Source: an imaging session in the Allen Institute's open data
# A visual cortex neuron that fires most when its inputs fall into slow waves

Eight times in nineteen minutes, the excitatory input to one neuron in a mouse's primary visual cortex changed character. The mouse sat almost motionless, and hundreds of sites across the dendrites began to receive glutamate together, in surges and lulls about a second apart. Each episode lasted roughly half a minute to a minute, and the input then became steady again.

The average glutamate signal changed little between the states, and the inputs described the visual stimulus about equally well. Yet the neuron was three times as active during the waves, and most of the extra activity was unrelated to the appearance of a stimulus. In this cell, an apparent change of brain state left the incoming visual message nearly intact while changing what the output meant.

## The cell and the experiment

A cortical neuron receives thousands of excitatory synapses, each releasing glutamate according to the firing of some other cell. Here both input and output were watched at once. A green sensor on the neuron's surface, iGluSnFR4s, reported arriving glutamate. It is known to resolve single synapses and to switch off in about 150 ms (Nature Methods, 2025, PMC12904790). A red sensor, RCaMP3, reported calcium in the cell body, which rises when the cell fires.

The neuron belonged to a four-month-old male wild-type mouse. Its cell body lay at a recorded depth of only 81 µm, near the border of layers 1 and 2. It is presumed excitatory, but its type was not confirmed. A fast two-photon microscope, SLAP2, followed 837 glutamate sites on about 0.7 mm of dendrite, in some twenty stretches between 54 and 98 µm deep. A site is a spot of glutamate signal, and close neighbours may share a synapse. "Pooled glutamate" below is the average over all sites. Signal sizes are percentage changes in fluorescence.

The head-fixed mouse had no task. It saw full-screen stripes, called gratings, drifting in eight directions at two cycles per second. Each lasted two seconds, with usually one second of grey between them. Every direction, and a blank, appeared 40 times. Pooled glutamate reached half its peak about 160 ms after the screen changed, both early and late in the session. The mouse could turn a wheel but walked for only about 18 seconds in all.

## 1. Separate dendrites enter and leave a wave state together

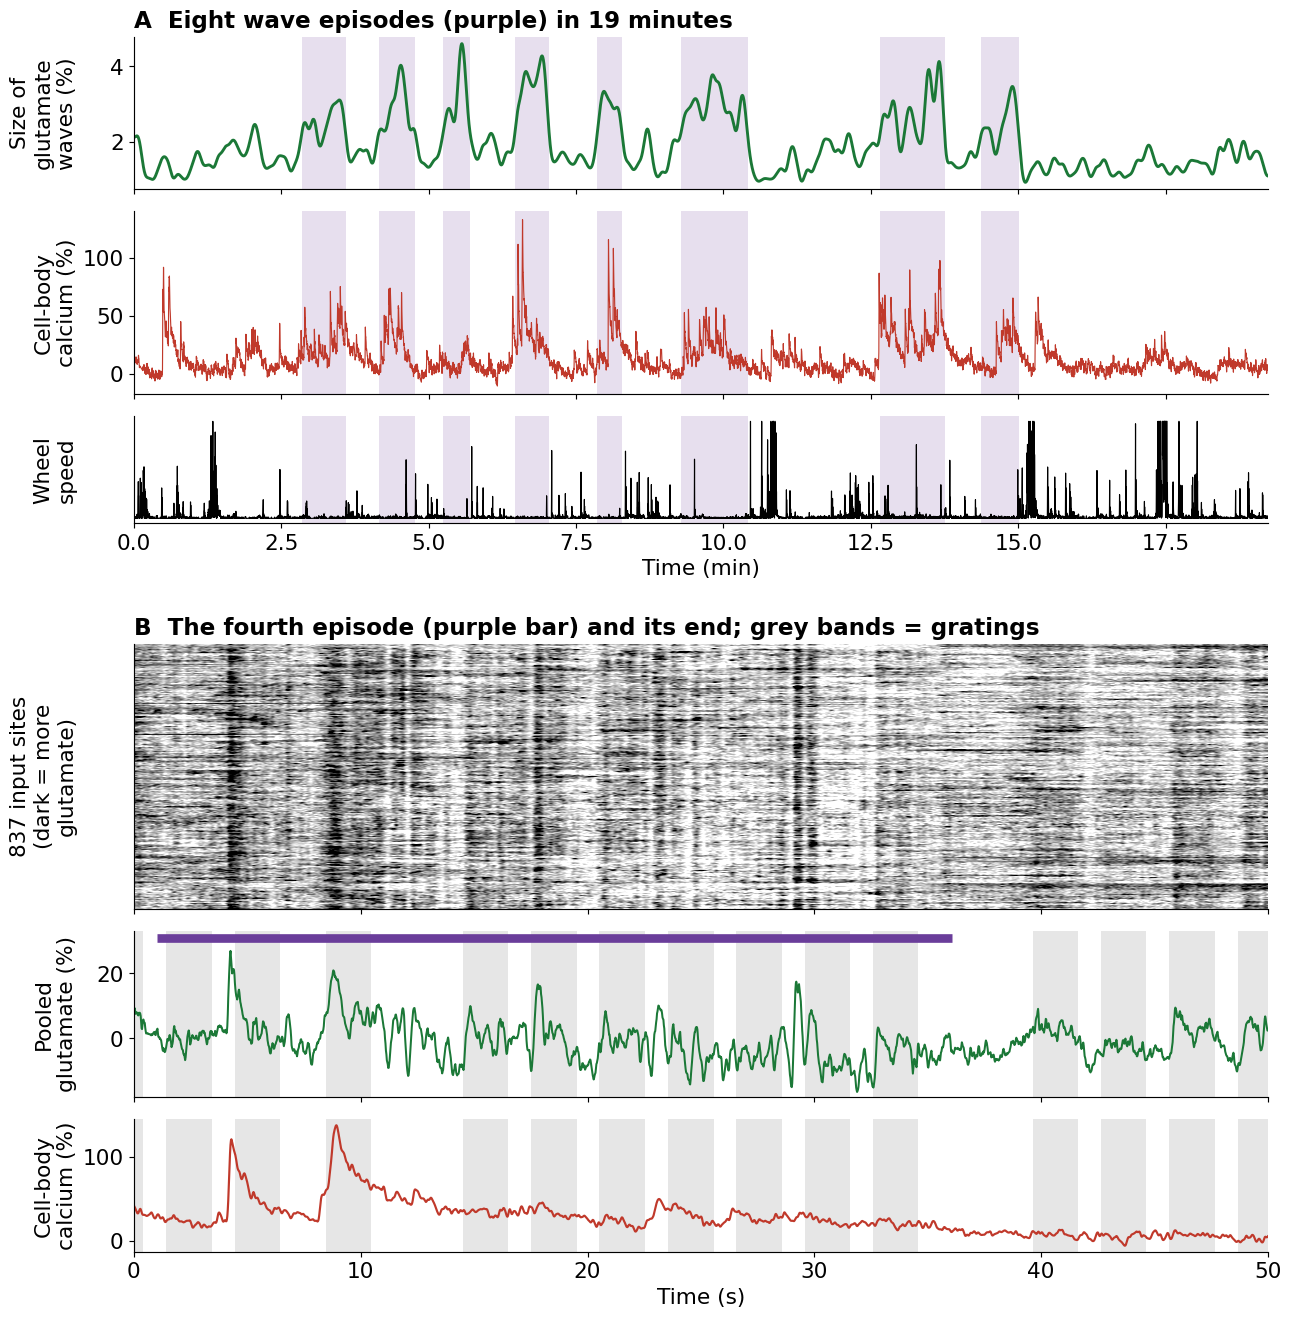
The eight wave episodes lasted 25 to 68 seconds and filled 30% of the session. The first six began at fairly regular intervals of 66 to 85 seconds. Within them, slow fluctuations of pooled glutamate that the gratings did not explain were twice as large as in the remaining time, here called the steady state (3.0% against 1.5%). The waves were irregular, and their power rose most, nearly fivefold, at 1.25 to 1.5 cycles per second. The two states, defined by the size of these fluctuations, shade into each other, so their boundaries are approximate.

The waves reached almost every recorded input. The microscope viewed two sets of dendrites through separate optical paths, and during episodes their pooled fluctuations correlated at 0.89, against 0.69 otherwise. Of all sites, 97% tended to rise and fall with the other set. Each took only a modest part, with a median correlation of 0.26. A typical site's fluctuations, measurement noise included, grew by just 8%. The large waves thus came from a small shared push on very many inputs.

Behaviour changed too. The wheel moved during 3.5% of episode time and 17% of the remaining time, a contrast matched by none of 2,000 random shifts of the episodes in time. A twitch or movement came within five seconds of the end of all eight episodes, although 60% of arbitrary moments also met that test. The tissue itself crept sideways by about 1 µm during episodes and returned afterwards.

Movement of the image does not explain the waves. Sideways motion accounted for under 1% of their variance, and adding estimated changes in focus raised this to only 13%.

The likely cause is a fall in arousal. Cortex is known to alternate between collective activity and silence during drowsiness and slow-wave sleep, when acetylcholine and noradrenaline are low. Head-fixed mice often fall asleep during imaging, can do so with open eyes, and show large dilations of cortical arterioles when they do (eLife, 2020, PMC7758068). Such dilation could explain the creeping tissue. That this mouse was dozing remains a guess, because no pupil, muscle or electrical brain recording was available.

## 2. Similar average input produces three times the output

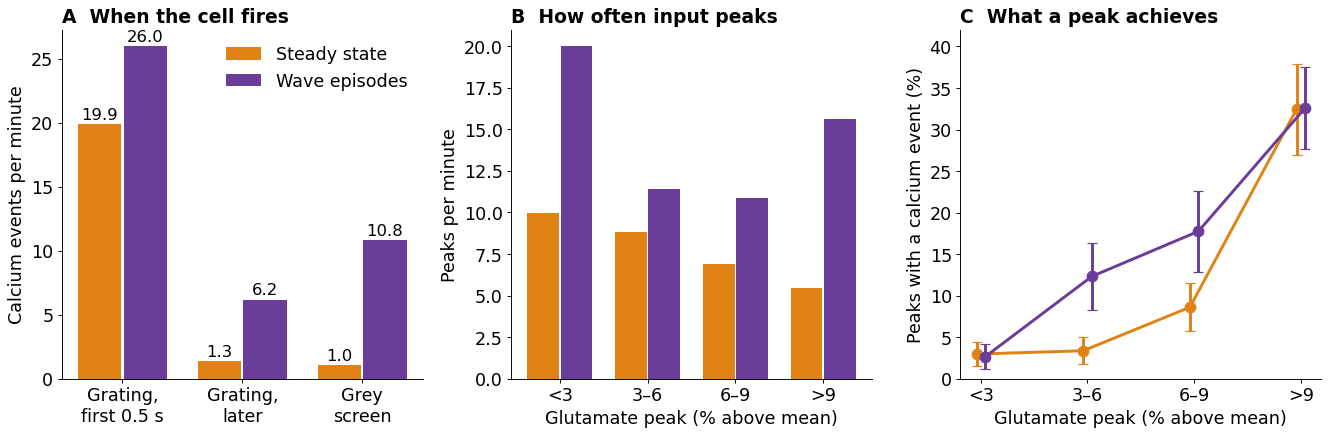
The cell body produced 113 clear calcium events, abrupt rises of at least 14% that probably mark one or more spikes. They came at 10.9 per minute during waves and 3.8 per minute in the steady state (p < 0.001 against shifted episodes), and seven of the eight episodes showed the increase. The largest events were the most unevenly distributed: 16 of the 21 rises above 40% fell within episodes.

Meanwhile, mean glutamate fluorescence differed between the states by only 0.2%. Most of that light is a steady background, but even the part attributed to brief release events was only 6 to 9% greater during waves.

The timing of the output changed as well. In the steady state the neuron signalled that a grating had just appeared. Of its 51 events, 37 fell in the first half second of a grating, a window covering 14% of the time. It then went nearly silent, although pooled glutamate stayed at about 60% of its peak. During waves, only 21 of 62 events fell in that window. The rate at grating onset rose modestly, from 20 to 26 per minute, while the rate on a grey screen rose from 1.0 to 10.8.

Brief peaks of input account for much of this. Pooled glutamate rose around 91% of calcium events and led them by about 60 ms, a delay that includes differences between the sensors. Large peaks, more than 9% above the mean, came 15.6 times a minute during waves and 5.5 times a minute otherwise. Overall they brought a calcium event about equally often, 33% and 32% of the time. The number and height of peaks predicted about half of the extra events.

Smaller peaks succeeded more often during waves (9% against 5%), but they also rose more steeply. Allowing for steepness raised the predicted share to roughly 60 to 85% and left no clear sign that the cell itself was more excitable.

The probable mechanism is the spike threshold. Glutamate spread evenly over time leaves the cell below threshold, whereas a similar amount gathered into abrupt surges carries it across. In the steady state, the onset of a grating is the main thing that gathers inputs in this way. During waves, the circuit does so by itself. Still, two thirds of large peaks brought no detectable event. Inhibition and unobserved dendrites presumably decided those cases.

The difference in firing remained when moments near movement were excluded (11.6 against 4.1 events per minute) and when the state was judged only from activity more than two seconds away (10.3 against 4.0). It also survived a generous correction for green light leaking into the red signal.

## 3. The cell's preference matches a bias among varied inputs

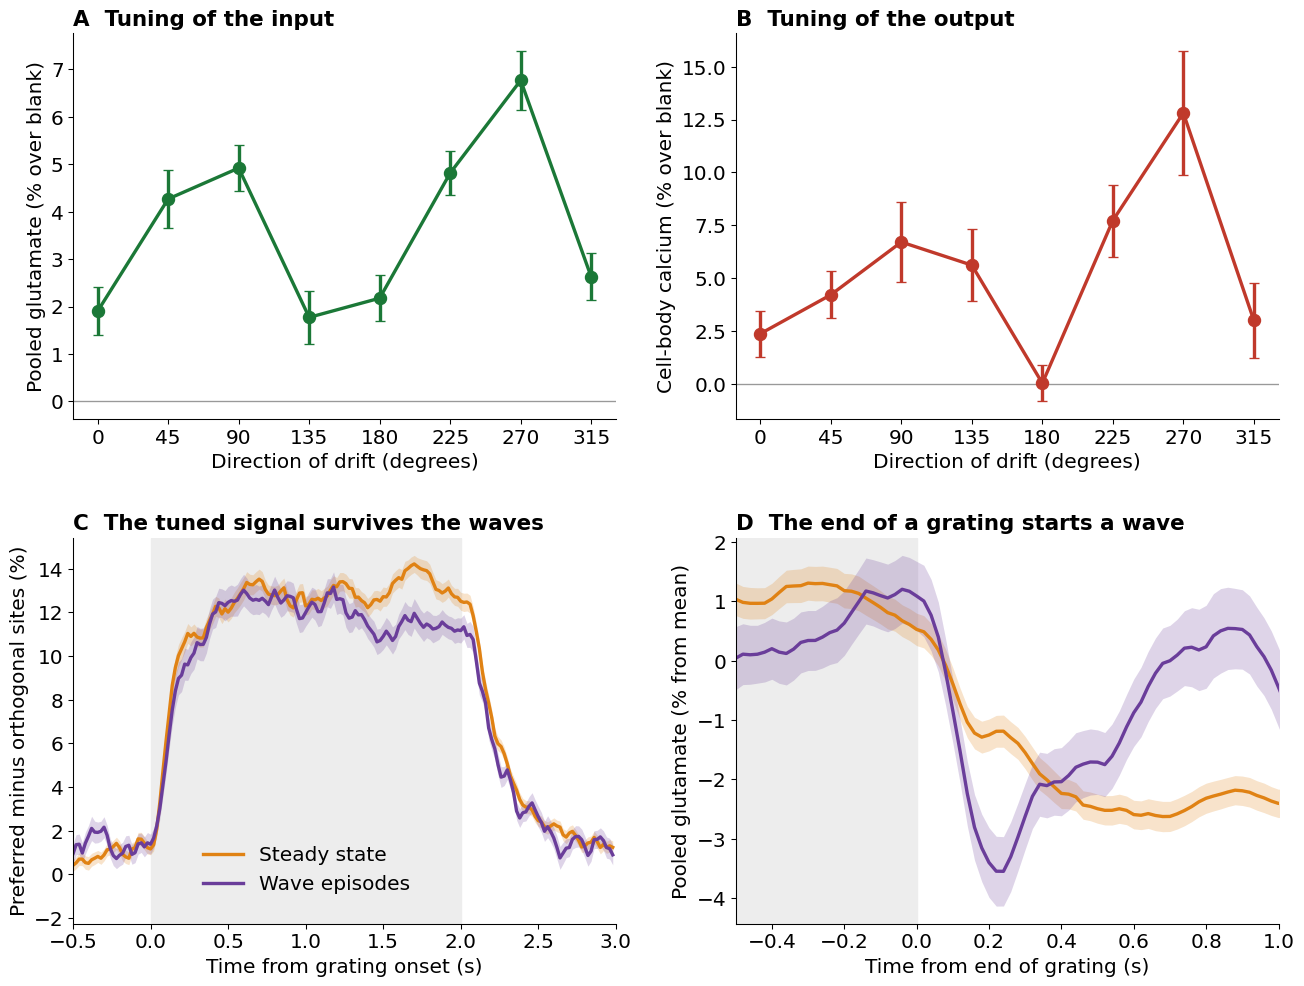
Nearly all sites, 783 of 837, distinguished between directions better than shuffled trials did. Among the 540 that were both tuned and clearly excited by their best grating, every direction had supporters, but in unequal numbers. The direction labelled 270° was preferred by 31%, where an even split would give 12.5%. That direction and its opposite together claimed 46% of these sites, and the perpendicular pair only 13%.

Pooled glutamate therefore rose by 6.8% for 270° and by about 2% for the perpendicular directions. The cell body also preferred 270°, with a mean calcium rise of about 13%. Its tuning curve correlated with that of the pooled input at 0.85 (p = 0.004), although 135° drove it more, and 180° less, than the input would predict.

The match was close in the first half of the session (0.94) but weak in the second (0.29). By then the red signal had faded and 270° no longer stood out in the cell body, while the tuning of the input was unchanged.

The neuron was a fairly unreliable reporter. Even its best grating brought a calcium event on only 18 of 40 trials. Across repeats of the same grating, trials with more glutamate gave more calcium (rank correlation 0.42).

A plain sum of inputs followed by a threshold could explain the preferred direction. The output was somewhat more selective for orientation than the pooled input, 0.41 against 0.31 on a scale from zero to one, but this difference lies within the uncertainty. Nothing here requires special amplification in the dendrites. The bias could reflect selective wiring onto this cell or a preference common to the surrounding cortex, and one neuron cannot separate the two.

## 4. The visual message survives the waves

One might expect a drowsy cortex to stop following the screen. These inputs kept following it. The tuned signal, meaning the extra glutamate at sites preferring the current grating over sites preferring the perpendicular one, kept 96% of its steady-state size during episodes (95% interval, 90 to 102%). Preferences for this comparison came from separate trials.

The pattern across sites identified the direction on all 98 held-out grating trials during waves, and on 221 of 222 in the steady state. A readout trained only on the steady state still got 97 of the 98 wave trials right. With just 30 random sites, where there was room for a difference to show, accuracy was 71% during waves and 75% otherwise.

Any cost was small. Accuracy from the earliest 0.3 seconds of the response was 91% against 96%, a difference within chance. The tuned signal began equally strongly in both states but sagged during waves, to 89% of its steady-state size in the grating's last half second.

The two signals probably coexist because they take different forms. A wave lifts nearly all inputs together, while a grating lifts some more than others. An observer who compares sites can ignore the wave. A cell body that adds them cannot, and adding also discards most of the pattern. Pooled glutamate and cell-body calcium each identified the direction on only 19% of trials.

In mouse auditory cortex, slow-wave sleep preserves the pattern of sensory responses but dampens them and sometimes abolishes them (Advanced Science, 2025, PMC12866753). The near absence of such losses here may mean a lighter state than established sleep, though that study concerned a different sense. It also shows that the eye was still seeing the screen.

## 5. What a grating leaves behind depends on the state

In the steady state, pooled glutamate simply subsided when a grating ended. During episodes it plunged to a trough at 0.24 seconds and rebounded to a peak at about 0.85 seconds, while the screen was still grey. From the early to the late part of that interval, glutamate rose by 3.0% during waves and fell by 1.0% otherwise (p < 0.01). The rebound appeared on average in all eight episodes. It was not seen after the 11 blanks that ended within them, though these are too few to be decisive.

The sudden loss of visual drive probably tips an already unstable network into a brief silence, from which it restarts together. The stimulus thus sets the timing of some apparently spontaneous waves. The cell body, however, was not clearly more active during rebounds than in other grey periods of an episode (14 against 10 events per minute).

The identity of the previous grating mattered little. The tuned signal was no weaker after a grating of the same orientation than after a perpendicular one (100% and 96% of average). The pooled onset response was somewhat larger after a blank than after a grating, 6.6% against 5.2%. This hints at general adaptation, but it was a marginal result among several comparisons (p = 0.04).

## 6. Branches carry mixtures of unlike inputs

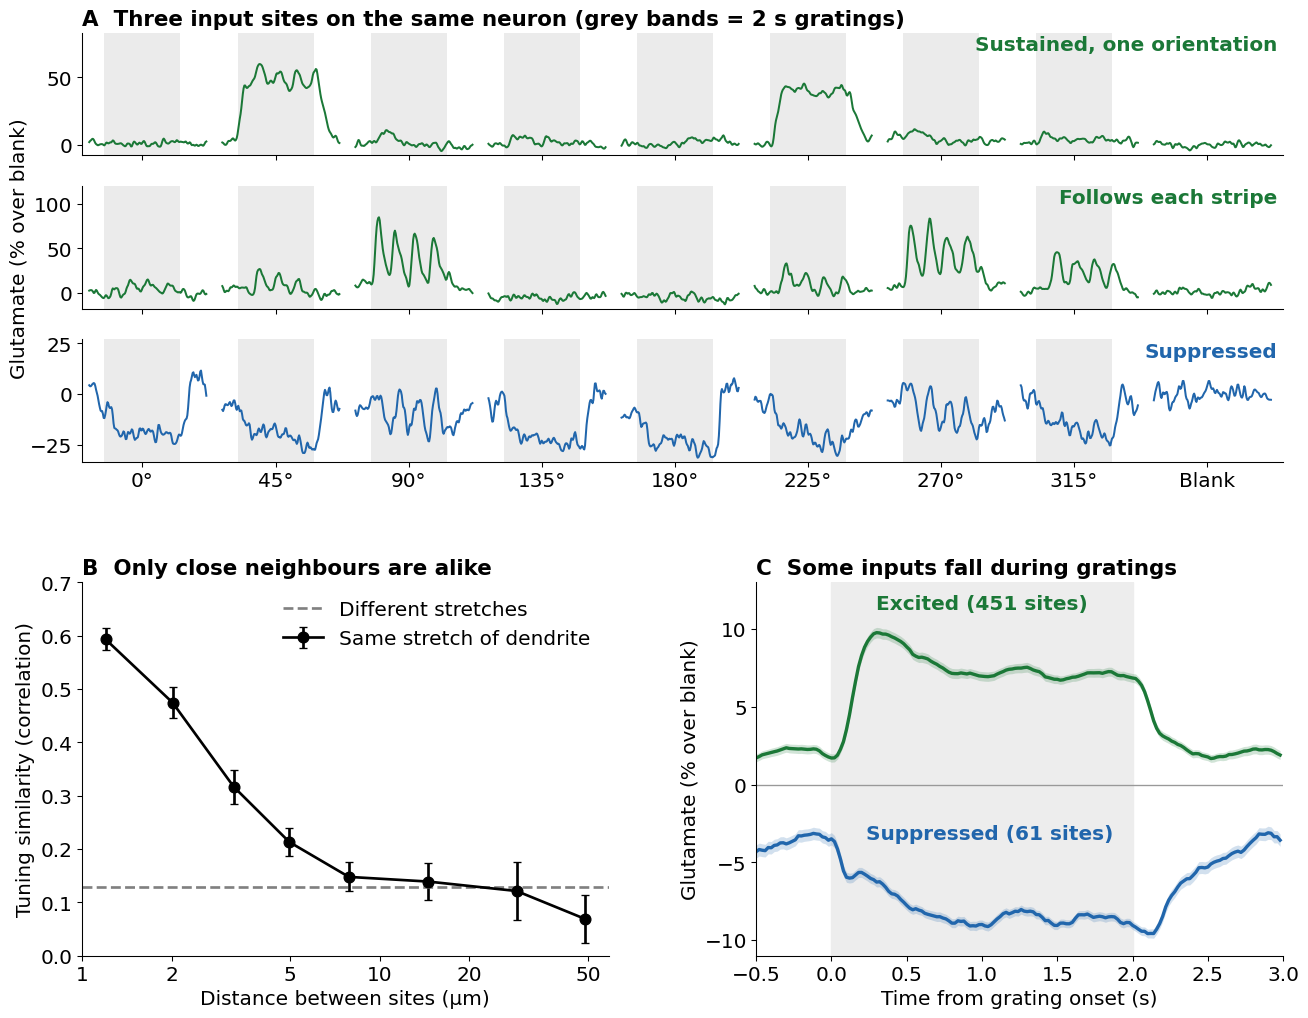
Individual inputs differed in timing as well as preference. Some held a plateau throughout their preferred grating, while others pulsed with each passing stripe. Of the 540 excited and tuned sites, 47% were locked to the stripe cycle, against 1% on blank trials. These styles resemble the classical complex and simple cells of visual cortex, and here both reach one neuron.

The pulsing inputs largely disagreed about when to pulse. Among the 81 that preferred 270°, only a quarter of the rhythm's amplitude survived averaging. Most directions were similar, although about 70% survived at 315°. The source cells probably view slightly different parts of the screen, so that each stripe reaches them at different times. The cancellation smooths the sustained input, and may help explain why the cell seldom fires late in a grating.

Sites less than 1.5 µm apart had similar tuning curves, with a correlation of 0.59 across separate trials. Similarity fell to 0.32 at about 3 µm and 0.15 at 6 to 10 µm. Beyond 6 µm, two sites on the same stretch of dendrite were on average no more alike than sites on different stretches, both giving 0.13. Depth made little difference: 0.14 for stretches within 5 µm in depth and 0.11 for those more than 25 µm apart.

Branches therefore showed no general specialisation. Fourteen of the 20 well-sampled stretches preferred 270°, like the cell as a whole. The similarity of close neighbours could be true clustering of synapses. But their trial-to-trial fluctuations were shared over the same few micrometres, as expected if glutamate or light spreads between sites, and that is the more cautious explanation. Keeping only 189 sites at least 4 µm apart left the cell's bias intact, with 33% of the excited and tuned ones preferring 270°.

## 7. Gratings turn some excitatory inputs down

Averaged over directions, gratings raised glutamate at 451 sites and lowered it at 61, or 7% of the total. The median fall was 7% relative to a blank, and 42 of these sites fell below the blank for all eight directions. Their signal sank through the first second of a grating and had not fully recovered after one second of grey.

The suppression was reproducible. Sites chosen from half the trials were also lowered in the other half, in 20 of 20 cases for one split and 32 of 33 for the reverse. They formed 27 separate patches on 18 stretches of dendrite. They were not merely shadows of bright neighbours, since 56 of the 61 still fell when combined with the sites around them.

These inputs apparently release glutamate on a grey screen and release less when stripes appear. Cells suppressed by contrast are known in the mouse retina, thalamus and cortex, and ordinary cortical cells silenced by local inhibition would look the same. Their origin here is unknown. Together they cancelled about 15% of the increase at the excited sites. They nevertheless joined the slow waves about as strongly as excited sites did (correlations of 0.24 and 0.27), so inputs that vision pushes in opposite directions rise together in a wave.

## What this one neuron shows

These results come from one cell, one mouse and eight episodes. Glutamate at the membrane is not synaptic current, some may have drifted from synapses onto other cells, and calcium probably misses isolated spikes. Pooled fluorescence sank by 2 to 3% over an average episode, so widening blood vessels may have dimmed the signal and hidden some rise in mean glutamate.

Within those limits, the neuron's preferred direction matched that of its commonest inputs, and it fired mostly when its inputs surged together. A downstream cell listening to it would have heard mostly grating onsets in the steady state and, a minute later, mostly the cortex's own waves, although the inputs carried nearly the same picture of the screen throughout.

